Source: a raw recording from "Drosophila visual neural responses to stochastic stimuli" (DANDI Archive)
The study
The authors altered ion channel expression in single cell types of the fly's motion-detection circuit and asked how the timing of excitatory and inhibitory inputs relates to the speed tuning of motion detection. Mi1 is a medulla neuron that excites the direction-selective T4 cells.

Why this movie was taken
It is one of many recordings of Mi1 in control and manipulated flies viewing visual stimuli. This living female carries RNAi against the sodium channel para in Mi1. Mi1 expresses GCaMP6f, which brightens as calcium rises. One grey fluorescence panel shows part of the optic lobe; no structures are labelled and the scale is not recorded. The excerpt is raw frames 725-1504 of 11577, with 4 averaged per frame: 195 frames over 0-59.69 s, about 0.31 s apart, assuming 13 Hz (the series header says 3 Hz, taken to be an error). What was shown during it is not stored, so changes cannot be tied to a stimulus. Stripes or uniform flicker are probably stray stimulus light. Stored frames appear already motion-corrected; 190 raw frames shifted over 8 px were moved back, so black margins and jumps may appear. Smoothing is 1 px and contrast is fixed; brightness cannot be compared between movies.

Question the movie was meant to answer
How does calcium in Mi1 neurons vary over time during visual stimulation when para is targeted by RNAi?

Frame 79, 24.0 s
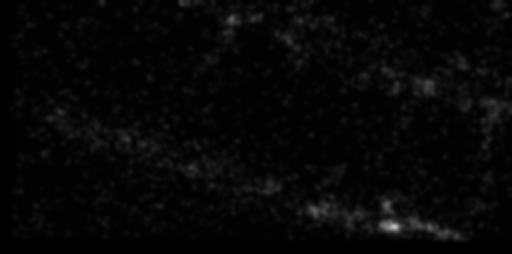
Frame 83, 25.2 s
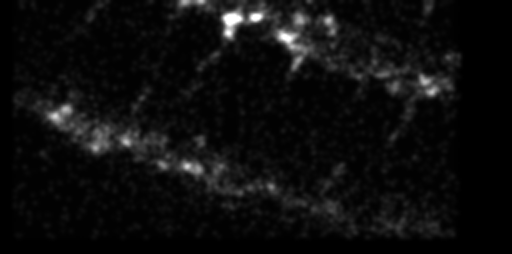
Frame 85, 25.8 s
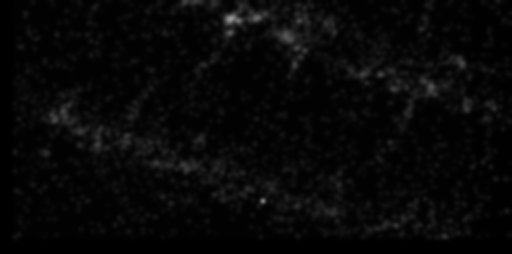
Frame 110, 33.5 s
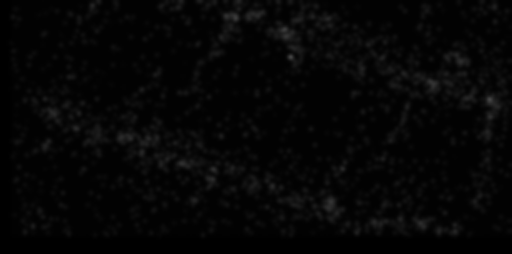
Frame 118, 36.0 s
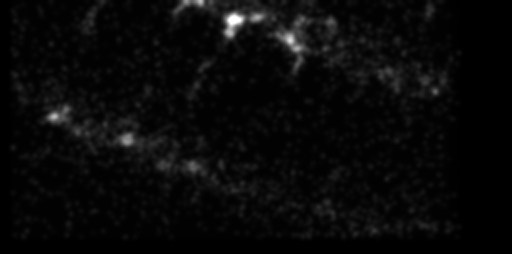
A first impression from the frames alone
The two waves with opposite layer lags are also the two fastest, as if the stimulus moved obliquely across two misaligned column rows. Seen in frames: at 24.0 s the lower edge arbors are bright while the upper ones are almost at rest, and by 25.2 s the far upper clumps are the brightest. At 36.0 s the far upper clumps lead, and by 37.2 s the lower edge stretch outlasts the upper band. The notes give these waves crossing times of 0.7-0.9 s and 0.6 s, against about 0.9-1.1 s for the others, which show little consistent lag. Inference: a feature moving at an angle to the imaged row would sweep it with higher apparent speed and reach two slightly different rows at different times. Opposite senses on that oblique axis would reverse the lag. One geometry would then explain both speed and lag without any layer-specific calcium dynamics. If the geometry fails, a direction-dependent lag within a single Mi1 cell would be unexpected, because Mi1 is generally regarded as not direction-selective.

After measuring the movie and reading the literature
Layer time lags fit differing receptive fields
In two of six waves of calcium activity in one fly, two bands of Mi1 neuron branches lit up in opposite orders, a pattern that fits the two bands containing cells that look at slightly different places, although receptive fields and the stimulus could not be checked.

Mi1 cells repeat once per visual column and preserve the eye's map, so a light feature crossing the scene should light their arbors in sequence. This clip shows six such waves. What could not be tested comes first: the stimulus is not stored, receptive fields were not mapped, cells are not singly labelled, and each lag sign occurs in one wave of one fly. The predicted relation between lag and speed is not established either (rho = -0.58, p = 0.23, six waves).

The observation itself holds. In 13 of 13 upper regions compared with a matched lower region, the upper one was later in wave 3 and earlier in wave 4, averaging 0.30 s later and 0.20 s earlier. These regions are not independent. The other four waves share a small lag of about 0.065 s. Waves 3 and 4 are the two fastest over 6 of 7 spans; over the seventh, wave 5 matches wave 3.

Processing is unlikely to have made the reversal. Averaging four raw frames and scan-line delay cannot change its sign. It persists in regions away from the blacked-out margin and in regions with little clipping. Without any pulse model, whole-band cross-correlation also reverses.

The geometric reading explains most of this. If waves 3 and 4 follow one oblique path in opposite senses, their average should leave the ordinary layer offset; it does, within 0.11 frame. Wave 4 is predicted from waves 1 to 3 even after row position and layer are removed (r = 0.66). One lower region, L97, differs from three close neighbours of its own band in the same reversing way, so depth alone is not required. A shaft below U428 keeps its clump's timing and fades before the lower band, as expected of a tilted plane.

Several results count against it. Lower-band support disappears without L97 (r = -0.43 to 0.03), and upper-band support weakens without U458 (-0.84 to -0.59). Pairwise offsets vary along the row more than fit error. The rightmost neurite looks continuous, yet its timing drifts from upper-like to lower-like, though its middle is dim and partly masked. A direction-dependent lag inside one cell therefore remains possible, at about 8%.

None of five other movies contains sweeps, and the source paper could not be opened. Published anatomy of retinotopic Mi1 cells in rows that are not straight makes differing column rows plausible. What is left as new is a small measured case and a caution: match receptive fields before reading layer lags as cellular delays.

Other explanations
1. Direction-dependent lag within single Mi1 cells: about 8%. For: the rightmost apparently continuous neurite shifts 0.5-1 frame. Against: L97 differs from neighbours of its own band; the U428 shaft keeps its clump's timing; equal even parts. All three are limited evidence.

2. Waves 3 and 4 are different stimuli (faster or differently shaped) rather than one path reversed, with layer timing otherwise unexplained: about 7%. For: stimulus unknown, no significant speed-lag relation. Against: symmetric shifts about the common offset.

3. Motion, masking, clipping or averaging as main cause: about 3%. Against: the result holds in the 22 regions left of the margin (+1.03, -0.59) and in 16 regions with at most 10% clipped pixels (+1.01, -0.70).

4. Scan-line timing or layer-specific indicator time course: may give the constant 0.065 s; cannot reverse sign.

5. para RNAi effect: about 2%; untested, since no control sweep exists.

Other or unknown: about 2%.

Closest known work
Nearest opened: PMC12488493 (passages). Same: Mi1 cells are columnar and retinotopic, arborise in M1, M5 and M9-M10, and their rows are not generally straight, so a flat slice may meet different rows (my inference). Differs: EM anatomy, no layer timing. Left as new: only the measured reversal of the band lag in two waves of one fly.

PMC13211874 (opened, passages): Mi1 GCaMP6f receptive fields; C2 and C3 not directional to edges in eight directions, similar kinetics across layers. Differs: passages read give no Mi1 layer lag during sweeps.

PMC4978522 (opened, passages): single-column stimulation; directional responses first appear in T4/T5. Differs: no Mi1 layer timing in the passages.

PMC7655108 (opened, passages): para localisation in T4/T5, Mi1 dendrites in M1 and M5. Differs: no timing.

PMC8658541 (search abstract only): receptive-field analysis with drifting stimuli, not this system.

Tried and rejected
Speed-lag covariance: not significant. Lower-band residual correlation: depends on L97, withdrawn as independent support. Centroid and half-rise timing agreed in sign but is biased by masked frames. Nine weak or unstable ROIs (Uax205, U90ax, ax340, ax380, ax488, U170ax, U185, ax480, ax405) left out of the model. Neurite fits are noisy, with no background subtraction applied. Clipping: up to 85% of pixels in the brightest ROI, but excluding clipped ROIs left the lags. Waves sought in other movies: none.

